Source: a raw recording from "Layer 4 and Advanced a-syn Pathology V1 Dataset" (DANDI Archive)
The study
Alpha-synuclein preformed fibrils, which seed Lewy-like aggregates, were injected into mouse primary visual cortex (V1), and neuronal calcium was imaged there in vivo months later. The Thy1-jRGECO1a mice cover the advanced stage. The file does not say whether this mouse received fibrils or was a control.

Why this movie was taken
It is one of many runs, spontaneous or with visual stimulation, collected to follow V1 activity. This is a spontaneous run, 12 months after injection, in a live mouse; no stimulus is listed. Two-photon imaging of jRGECO1a, a red calcium indicator in excitatory neurons: it brightens when they fire and does not label aggregates. Left: fluorescence, fixed contrast. Right: same field, dF/F above each pixel's 30th percentile in this clip, 0% (black) to +26% (white); fine speckle is noise, embossed edges are tissue motion. The clip is 0-59.6 s, 150 frames, 0.4 s apart, cut from within a longer run (raw frames 2073-2672 of 3000, 10 per second). Four raw frames are averaged per frame, then aligned and smoothed in time and space, so brief events are blurred. Bleaching is not corrected. Scale not recorded; the picture may be rotated or mirrored.

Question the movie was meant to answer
Is there spontaneous calcium activity in this field, and if so, where, when and how coordinated is it?

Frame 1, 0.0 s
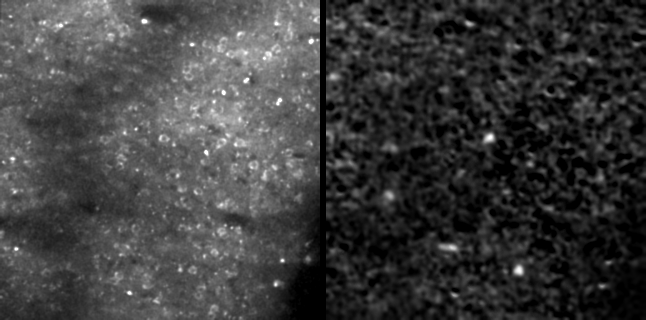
The system is the excitatory network of primary visual cortex in a living mouse. Many neurons appear as rings because jRGECO1a fills the cytoplasm and is largely kept out of the nucleus; dark bands and patches are probably shadows of overlying blood vessels. When a neuron fires, voltage-gated channels admit calcium, the indicator binds it and brightens, and pumps and buffers then restore rest over roughly a second, so each flash reports recent spiking. Small, solid bright spots in the fluorescence need not be active cells: in other work jRGECO1a accumulates in lysosomes, and ageing neurons gather autofluorescent lipofuscin. They are not evidence of alpha-synuclein aggregates.

With no stimulus listed, the run probes activity generated by recurrent cortical circuits, ongoing thalamic input and behavioural state. Seeded synuclein pathology could alter it by impairing synapses or excitability, but this animal's treatment is unknown.

At the start the network is sparsely active. Two compact, soma-sized sites, one near the centre of the field and one well below it, stand clearly above their own baselines, with a few weaker ones to their left, while most neurons show nothing above noise. The active sites are scattered, with no sign of a population-wide event; whether any of them fire together needs later frames.

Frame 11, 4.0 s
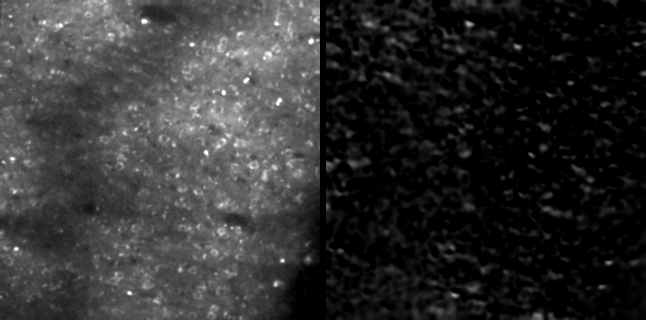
Three neurons fire in overlapping but not identical bouts, then the visible network falls quiet. The central cell and the lower cell brighten further, peaking near 0.4 s, and a third, between them in depth down the field and faint at the start, becomes the strongest; by 1.2 s the first two are fading while the third is at its peak, and by 2.0 s it too is almost at rest. Decay within about a second fits calcium being cleared after a short burst of spikes, with the third cell probably firing later or longer.

Activity then moves to other cells: one near the left edge and two at the lower edge at 2.0 s, and one in the upper right at 2.8 s. This is turnover among scattered neurons, with no travelling front; the early overlap could reflect shared input or chance.

At 4.0 s no soma stands out clearly. The diffuse signal has fallen only to its usual low level, and the embossed edges mark a displacement of the tissue by a small fraction of a soma that was already present by 2.4 s. This is therefore a lull in the visible somata, not evidence that the network is silenced.

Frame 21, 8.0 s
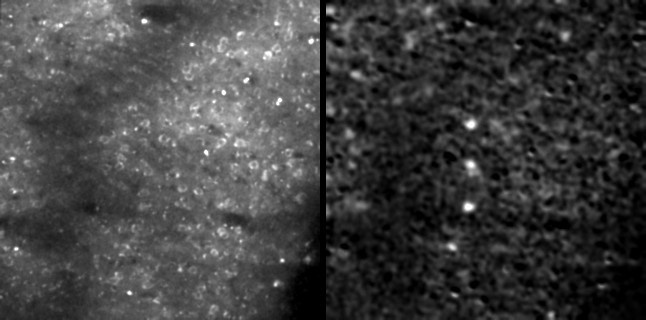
The network comes out of its lull in two separate small groups of neurons, not one population event. From 4.0 to 5.2 s no soma fires convincingly. By 6.0 s several scattered cells in the lower half are bright, including one near the left edge and a loose group below the centre. Two of that group remain bright at 6.8 s. One has faded by 7.2 s, while the other stays above baseline through 8.0 s, probably because repeated spikes renew its calcium faster than pumps clear it. This persistent cell is the third neuron of the opening bout, firing again.

At 8.0 s three cells in a column through the centre light up together, all inconspicuous at 7.2 s. Shared recurrent or thalamic input could recruit them jointly, but a single coincidence at this time resolution does not show that they are connected.

The diffuse signal also rises across the field at 8.0 s, by about 4%. The small solid spots, which carry little calcium-dependent signal, do not dim as it rises, as they should if the plane lost focus; their weaker relative rise leaves them as dark pits. Neuropil activity, from many axons and dendrites at once, is therefore the likelier source, while the compact somatic signals show which cells fire.

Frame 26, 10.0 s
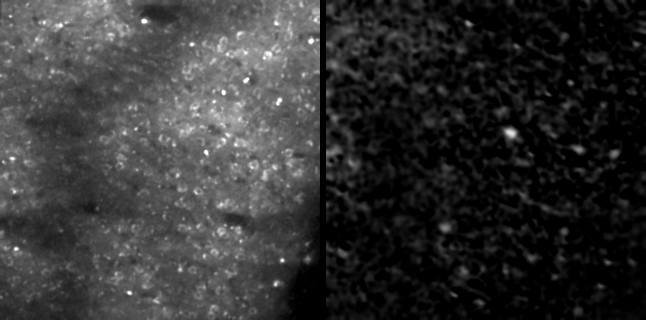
The three cells that lit up together do not stay together, and activity passes to a different, scattered set of neurons. The middle cell has nearly faded by 8.4 s and the upper one by 8.8 s, while the lowest stays above baseline to 9.2 s and is faint at 9.6 s. Their different decays suggest that the cells fired for different lengths of time, so any shared drive at 8.0 s was brief.

A neuron right of centre begins to brighten at 8.8 s, is strongest at 9.2-9.6 s and is declining at 10.0 s, as expected if calcium enters during a burst of spikes and is then cleared. The haze beside it could be active neuropil or an out-of-focus neighbour. Weaker sites at the upper left, left edge and right side overlap with it at 9.2-9.6 s, a loose co-activation of a few distant cells.

The diffuse signal rises and falls over the same period, but it has swung like this before, so it is weak evidence of population activity.

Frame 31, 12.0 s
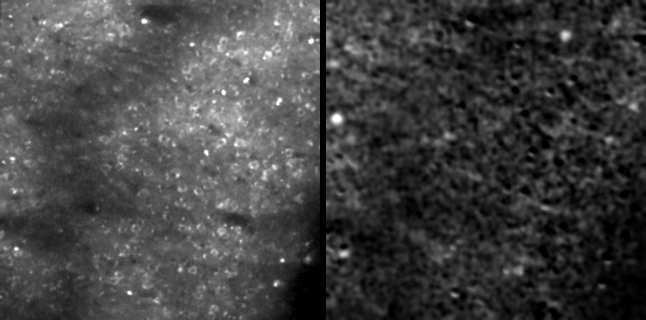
Activity passes from a pair of neighbouring neurons to cells spread toward the edges of the field, again without a population-wide event. The cell right of centre is nearly at rest by 10.4 s. A neuron in the lower half, left of centre, peaks at 10.4 s, then fades as a close neighbour just below it brightens at 10.8-11.2 s, before that one also returns near baseline by 11.6 s. The neighbour is the same cell that was strong at 1.2 s and again at 6.8 s, so it is one of the most readily recruited in the field. One of the pair could be driving the other, but a single succession could equally be shared input or chance.

A right-edge site is active at 10.8-11.2 s. An upper left-edge neuron peaks near 11.6 s, and a second, lower on that edge, becomes the strongest at 12.0 s as the first fades. Cells at the upper right and lower left brighten alongside the second, a loose co-activation across distant sites.

The diffuse signal rises from 11.2 s. The solid spots rise less than their surroundings rather than dimming, so a gain in neuropil calcium explains this better than a loss of focus.

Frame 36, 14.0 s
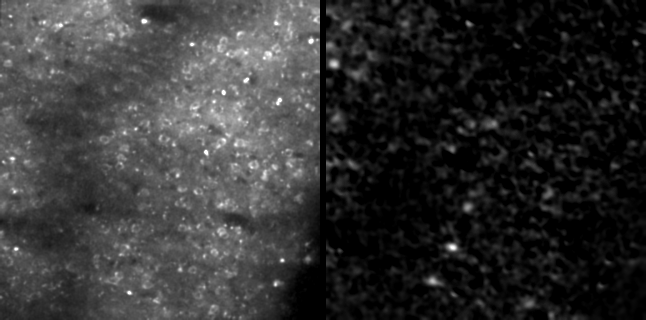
Activity moves from the edge cells back to the centre and lower half, largely by re-recruiting cells that have fired before. The strong left-edge neuron stays bright to 12.4 s and is mostly cleared by 12.8 s, while its upper-right and lower-left partners are already weaker at 12.4 s, so their co-activation was brief.

The lower-half neuron last active at 10.8-11.2 s appears again at 12.8 s and stays bright through 14.0 s, probably renewing its calcium with repeated spikes. The upper cell of the column seen at 8.0 s starts with it, peaks at 13.2-13.6 s and fades by 14.0 s; a neighbour joins at 13.6 s. The lowest cell of that column strengthens by 14.0 s, along with another lower cell that is new. The upper left-edge neuron, last active near 11.6 s, also brightens from 12.8 s. Repeated use of the same cells suggests that some are more excitable or receive stronger input, though the column does not return as a whole.

The diffuse signal falls overall while these somata become active, so it does not simply follow local somatic firing.

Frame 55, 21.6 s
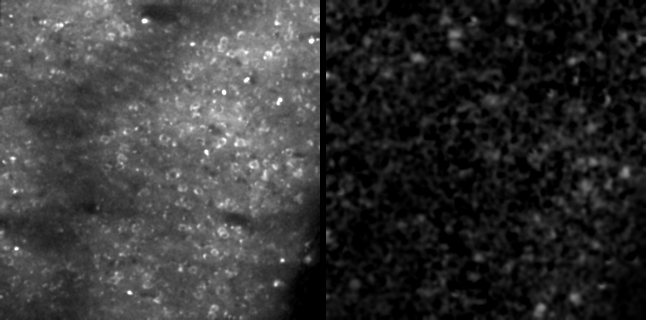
Part of the earlier active set fires again together, before activity scatters. The central neighbour from 13.6 s is still bright at 15.2 s, when the three lower-half neurons active at 14.0 s have returned near baseline. All three are bright again at 16.4 s, alongside two left-edge cells and a strong lower-edge cell. Shared recurrent or thalamic input could reactivate such a group, but two of the three have also fired apart from the others, and two joint occurrences do not establish an ensemble.

By 17.6 s only one of the three remains weakly raised. Separate cells follow: low on the right and one in the upper right at 18.8-19.2 s, then in the centre and lower half at 20.4 s. At 21.6 s weak sites lie at the upper left, right side and lower edge, with no population-wide event.

The upper field dims broadly near 18.8-19.2 s, by about 2%. Fine specks and crescents there are unreliable, but the upper-right site is a neuron whose whole ring brightens and then recovers, so its firing is credible.

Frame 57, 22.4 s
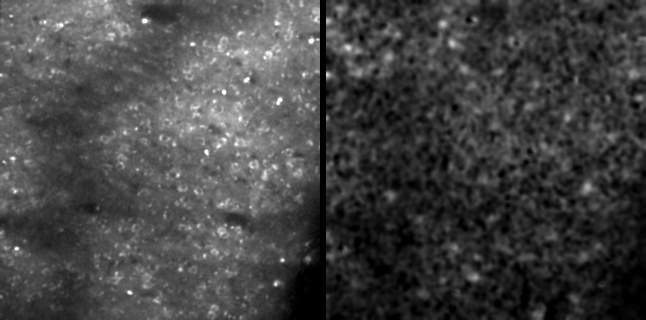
The diffuse signal rises across most of the field while only a few somata fire, so this is not a population-wide burst of cell-body activity. The rise is clear in the upper half by 22.0 s and nearly field-wide by 22.4 s, about 5% above its usual level. Axons and dendrites active together in the neuropil probably produce it, perhaps with a change in arousal. The dark pits that accompany it are small solid spots that brighten less than the tissue around them; they do not dim, which argues against a loss of focus as the main cause.

In other work, neuropil signals in V1 are coherent over at least 200 μm and much more strongly correlated than pairs of cells [PMC5519560], so a shared diffuse swing with sparse somatic firing is a familiar state.

Among the compact sites, a neuron on the right side, faint at 21.6 s, is strongest at 22.0 s and still raised at 22.4 s, consistent with a short burst followed by calcium clearance. Its neighbour nearer the right edge fades as it brightens. The two lower-edge cells hold to 22.0 s, then weaken, while one in the lower half emerges. Several sites at the upper left brighten with the background, one of them clearly compact by 22.4 s.

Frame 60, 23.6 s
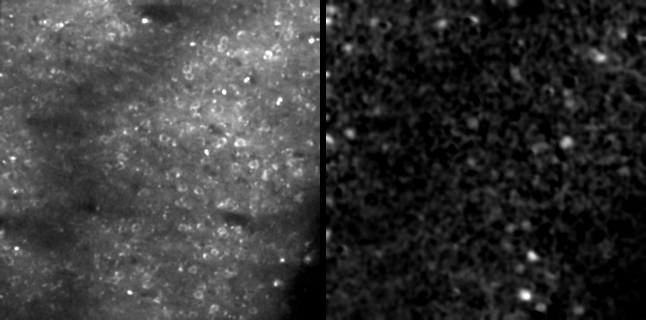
Four scattered neurons become active together as the diffuse signal falls away, so a loose co-activation emerges from a quieter background. One cell right of centre and two in the lower part of the field are weakly raised at 23.2 s and much brighter at 23.6 s, and an upper-right cell joins mainly at 23.6 s. The cell right of centre also brightens as a soma in the fluorescence. Calcium is probably building up in these cells during short spike bursts. Shared input is possible, but the number of active sites is no higher than independent firing at each cell's own rate would often give.

The previously active cells drop out at different times: the right-side neuron by 22.8 s, and the lower-half one after peaking at 22.8 s. An upper-left neuron strengthens at 22.8 s and stays bright at 23.2 s although the background has already fallen, so it is firing in its own right.

As near 14.0 s, diffuse and somatic signals move in opposite directions. The solid spots keep their contrast as the diffuse signal falls, so the neuropil is probably subsiding while these somata fire.

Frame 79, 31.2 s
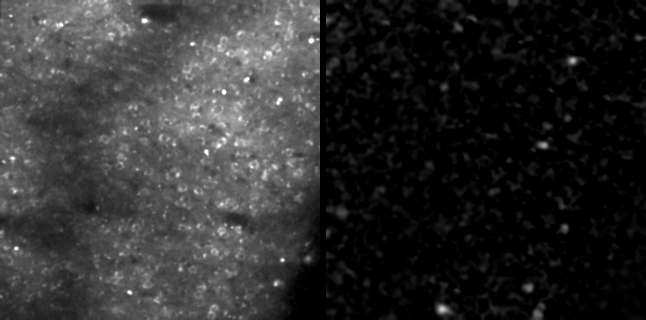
The network keeps passing activity through small, changing sets of neurons. None of the four cells active at 23.6 s stays bright at 24.8 s, when two neighbours at the lower edge dominate. At 26.0 s three upper-field somata are bright together, while one lower-edge site remains active, probably through repeated spiking.

At 27.2 s the diffuse signal falls about 3% below its usual level almost everywhere, yet a few compact sites persist. The solid spots dim much less than the tissue around them, so this is probably a pause in neuropil activity rather than a focus shift; the persisting cells show that firing has not stopped.

By 30.0 s two central neurons several soma widths apart, inconspicuous at 28.8 s, are strongly active as the background rises; both have faded by 31.2 s, consistent with a short shared drive or chance. A new lower-edge cell is then the brightest. An upper-right neuron stays active from 26.0 to about 28 s and fires again at 31.2 s, and one right of centre is raised at 27.2, 30.0 and 31.2 s. Solid spots close to the latter hold steady as it brightens, so these are re-recruited cells.

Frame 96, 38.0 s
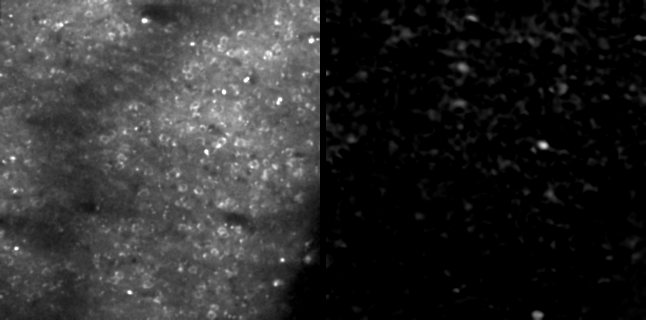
The network produces its broadest co-activation of this stretch at 35.6 s, between much sparser states. At 32.4 s a single central neuron dominates, and an upper-right one follows at 32.8-33.2 s. The diffuse signal then rises mainly in the lower half at 33.6 s and falls again, and at 34.4 s few somata are convincing.

By 35.6 s a left-edge neuron has become very bright, joined by two central cells, several in the lower half and one at the upper right. Shared recurrent input or a change in arousal could recruit cells this far apart. However, only about a tenth of the sites that fire during the clip are active together, which independent firing would also reach at times. The left-edge cell is only faint by 36.8 s, as expected once calcium from a strong burst is cleared.

The central neuron from 32.4 s is active again at 36.4-36.8 s, three cells in a short column in the upper field fire at 36.8-37.6 s, and a lower-edge cell seen at 33.6 s returns at 38.0 s. The neuron right of centre also recurs then, brightening by about a quarter beside solid spots that stay constant, so it is firing rather than coming into focus. Somatic activity is sparse in the lower field as its diffuse signal falls.

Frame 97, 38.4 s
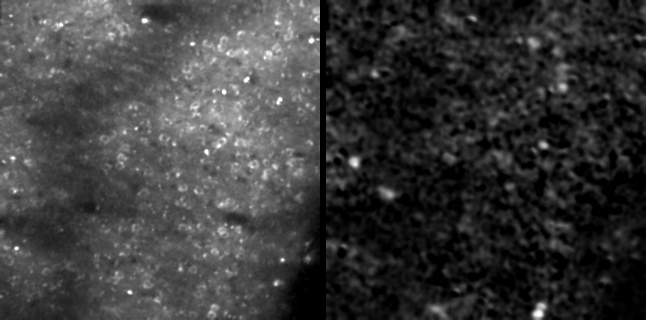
A new, loosely synchronous set of neurons becomes active as the network leaves the quiet state at 38.0 s. Two cells toward the left edge, not distinguishable at 38.0 s, are clearly bright 0.4 s later. The lower-edge cell strengthens and a signal appears just above it, from a close neighbour, while weaker sites emerge at the upper right. The number of active sites triples within one frame. This fits rapid calcium entry during spike bursts that begin nearly together, and points to shared recurrent, thalamic or state-related drive more than the scattered overlaps before it.

The diffuse signal rises about 4% across nearly the whole field at the same time, with many dark pits. The pits are small solid spots that brighten less than the tissue around them, so neuropil activity is the likelier source and the compact cells are not products of a focus change.

The neuron right of centre weakens as the others begin, as expected from calcium clearance after its own bout, and two weak upper-field sites left of centre also fade.

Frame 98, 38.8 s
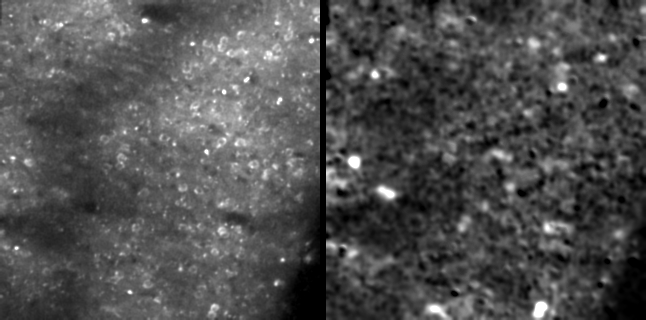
The co-activation that began at 38.4 s becomes a population bout. The two cells toward the left edge and the lower-edge pair brighten further, so calcium is probably still entering with continued spiking. Cells at the upper left and upper right also intensify, and a lower-edge neuron left of the pair, faint before, joins strongly. Several of these somata brighten by 30-40% in the fluorescence. About 27 of the 121 sites that fire in this clip are now active together, where independent firing at each cell's own rate would almost never exceed 17. A shared drive, from recurrent circuits, thalamus or a change in arousal, is therefore needed.

The diffuse signal rises across nearly the whole field, by almost 10% since 38.0 s, and a patch in the lower half, right of centre, emerges with it. Dark pits coincide with the small, solid bright spots seen in the fluorescence. Most of those spots brighten too, but less than the tissue around them, as expected where lysosomal or autofluorescent signal dilutes the calcium response. A loss of focus should dim them, so the rise is probably neuropil activity accompanying the bout. The neuron right of centre has faded, fitting calcium clearance.

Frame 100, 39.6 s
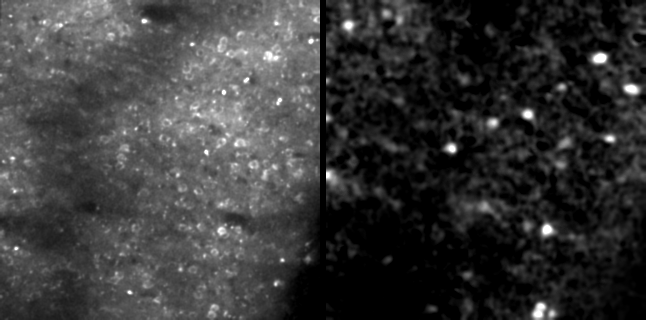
The population bout turns over as it proceeds: firing passes from the left-edge neurons to cells in the centre and on the right, while the lower-edge pair stays active. The two left-edge cells weaken by 39.2 s, the lower one faster, and are gone by 39.6 s, consistent with calcium clearance after a burst. Two cells in the upper right, a central neuron and one farther right strengthen at 39.2 s and stay bright. By 39.6 s three more sites join, at the upper left, between the central pair and near the right edge. The weight of activity thus shifts toward the upper right over about a second, but cell by cell: onset time does not follow position closely enough to make a travelling wave. The staggered onsets suggest sequential recruitment, perhaps through shared recurrent input.

The diffuse signal drops sharply by 39.6 s, most in the lower left, and the pits largely vanish. The solid spots keep their contrast to this point, so subsiding neuropil activity is the better explanation. The patch in the lower half, right of centre, narrows to a compact, bright soma, a neuron about 35% above its baseline that fires on through the fall.

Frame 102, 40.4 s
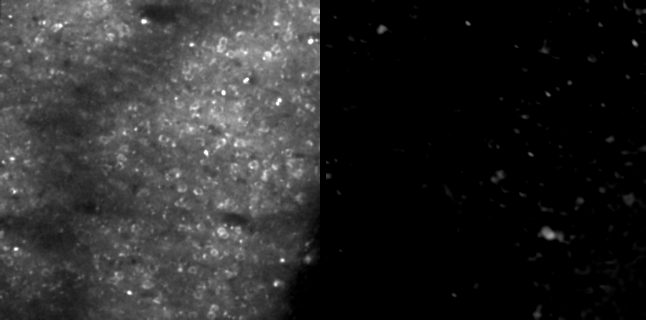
The bout ends with its later-recruited neurons clearing calcium quickly, while the tissue shifts at the same time. At 40.0 s the two upper-right cells, the central group, the cell near the right edge and the lower-edge pair are all still recognisable but have lost about half their signal or more in one frame. By 40.4 s most are gone or barely visible. Such speed needs only that spiking stopped: in Thy1-jRGECO1a mice the half-decay after visual responses is 0.11-0.18 s [PMC6181368]. The cells recruited first had already cleared, so this is the end of a sequence rather than one abrupt silencing.

The diffuse signal falls to about 5% below its usual level almost everywhere. The field also slides sideways between 38.8 and 40.4 s, by less than a tenth of a soma, and many solid spots dim slightly as well, so brain movement with a small focus or brightness change probably deepens the fall. A lull in neuropil activity after the bout may contribute. The tiny positive specks are solid spots that dimmed less than their surroundings, not new firing.

Residual signal remains beside the lower-half soma right of centre, although it is smeared. A weak upper-left site is less secure.

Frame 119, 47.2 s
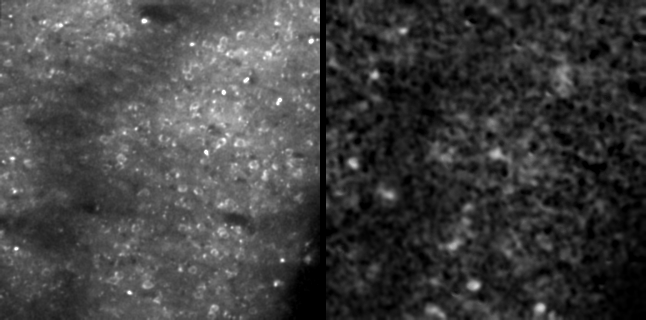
The network resumes sparse firing by 41.6 s, with different single cells and pairs dominating in turn, so the darkening at 40.4 s was not lasting silencing. One neuron left of centre, active before at 30.0 s, is very bright at 41.6 s, while the lower-half soma that outlasted the co-activation is no longer distinct. By 42.8 s that neuron has faded and two lower-half neurons dominate, one already faint at 41.6 s, joined by weaker cells toward the left edge. Both are quiet at 44.0 s, as expected once calcium from short bursts is cleared.

At 44.8 s two neighbours brighten below the centre. The lower is much stronger at 46.0 s, alongside a cell to its lower right, and remains weakly raised at 47.2 s, probably through renewed or prolonged spiking. Its partner at 46.0 s is gone by then. These two are the same cells that overlapped at 0.4-1.2 s, so a pair can be recruited together again after most of a minute.

At 47.2 s scattered cells on the left, in the centre and at the lower edge begin to brighten together. Several, including the two toward the left edge and the lower-edge cells, belong to the set that fired at 38.4-38.8 s. The diffuse signal rises field-wide with them while solid spots do not dim, which favours neuropil activity over refocusing; the broad upper-right patch has no clear soma yet.

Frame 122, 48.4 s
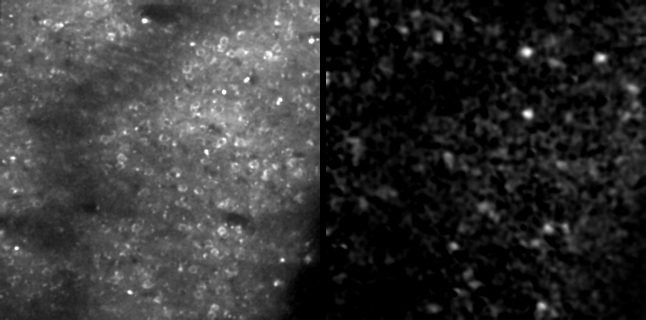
The network repeats its earlier population bout, with largely the same neurons in largely the same order. By 47.6 s the two cells toward the left edge, the upper-left cell below a newly strong one, and the lower-edge neurons all brighten together, as they did at 38.8 s, now with a strong central neuron. At 48.0-48.4 s they fade, the lower-right-edge cell last, as three upper-right cells and the lower-half soma right of centre rise; two of those three and the lower-half soma were also late members at 39.2-39.6 s. Of 22 sites active from 47.2 to 48.4 s, 20 had taken part in the first bout, where about 6 would be expected by chance. All ten that led the first bout lead again, and eight of the ten later ones follow again.

This is the behaviour of an ensemble: recurrent connections, or the same external or state-related input arriving twice, recruit a fixed set in a fixed order. Other work also finds recurring spontaneous ensembles in mouse V1 [PMC8376248]. Whole somata brighten while solid spots beside them stay fixed, so a repeated focus shift is an unlikely explanation. There is a shift of activity toward the upper right, but among scattered cells, not as a continuous front.

The diffuse signal rises with the bout and falls below baseline by 48.8 s.

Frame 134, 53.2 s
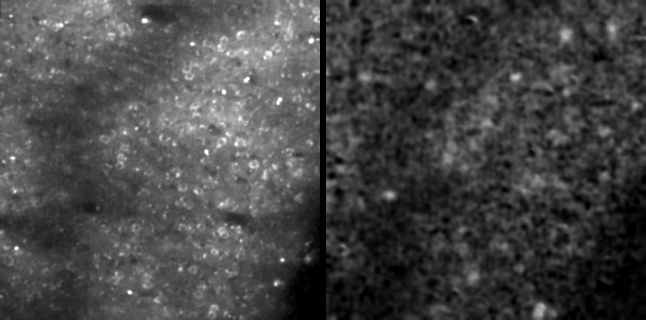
After the repeated bout, activity narrows to two neurons that fire repeatedly, then spreads thinly again. Two of the three upper-right cells are no longer distinct by 49.2 s and the third is only faint, consistent with calcium clearance. A neuron just left of centre, the one that dominated at 41.6 s, and one right of centre are active then. The first weakens by 50.8 s while the second strengthens, and both are bright at 51.6 s. The right-hand cell is gone by 52.4 s and its partner fades later, so they overlap without a fixed link. A shared input could recruit both, but so could chance.

The diffuse signal falls to about 5% below its usual level at 49.2 s, yet the small solid spots keep their brightness. This is therefore a real drop in calcium-dependent signal around the cells, probably a lull in neuropil activity after the bout, and not a loss of focus. The two active somata show that it is not silencing. The right-hand neuron stays bright over this dark background and a brighter one at 51.6 s, while solid spots beside it do not change, so its firing is secure.

By 53.2 s scattered cells at the upper right, left and lower edge replace them. The diffuse signal rises again by about 5% while the solid spots rise less, which again favours neuropil activity.

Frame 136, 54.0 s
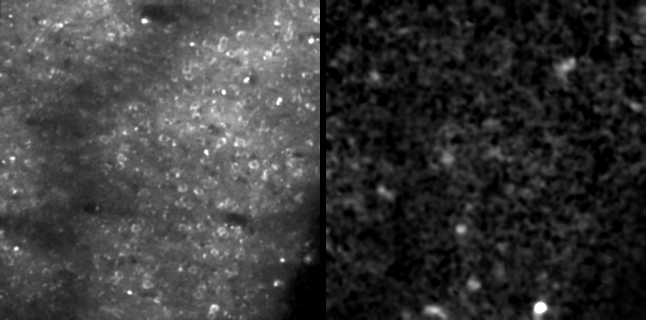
The network concentrates its activity in a few neurons as the diffuse signal falls away, with one lower-edge cell dominating. That cell, the strongest member of both population bouts, is already raised at 53.2 s, is much brighter by 53.6 s and stays so at 54.0 s, when its soma is also brighter in the fluorescence, so repeated spiking is probably renewing its calcium. Three other early members fire weakly with it: the lower-edge site to its left, which strengthens over the same period, and two cells toward the left. Their later upper-right partners do not follow. This looks like a partial start of the same ensemble, although so small an overlap could also arise by chance.

A lower-half neuron appears by 53.6 s and persists, while a neighbour below it stays moderately active throughout. In the upper right, the three cells active at 53.2 s fade at different rates, one of them within a frame, as a new site between them brightens by 53.6 s. Its irregular outline suggests adjoining neurons or a soma with a nearby dendrite. This is local turnover, with no visible wave.

These signals outlast the background drop at 54.0 s, which makes their firing credible; the drop itself is probably subsiding neuropil activity, since solid spots keep their contrast.

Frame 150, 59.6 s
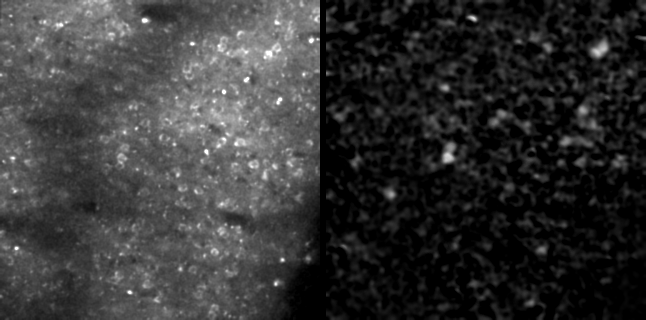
The network moves from one dominant lower-edge neuron to brief firing in small groups, ending in the upper half. The lower-edge cell stays bright at 54.8 s while almost everything else drops below baseline, making firing credible, and is nearly gone by 56.0 s, as expected after calcium clearance. Two upper-right neurons fire in succession meanwhile, the first strongest at 54.8-55.2 s and the second at 55.6 s; the second was also active at 26.0 and 31.2 s. A neuron just right of centre in the lower half, last seen at 42.8 s, is then the strongest, but is no longer distinct by 56.8 s.

At 56.8 s the diffuse rise comes with streaked edges, and solid spots brighten as much as the tissue around them, so movement or a brightness change probably contributes there. The dark field at 57.6 s is only slightly below baseline, and silencing is not established. A crescent beside a solid bright spot near the top edge is also likely motion.

At 58.4 s three cells left of centre, in the upper field and near the middle, brighten together. By 59.6 s two adjoining cells left of centre are strong, a left-side bout member active at 53.2-54.0 s has returned, and an upper-right neuron brightens, visibly in the fluorescence too. Shared input could recruit them, but chance remains possible, and the ordered bout does not recur before the clip ends.

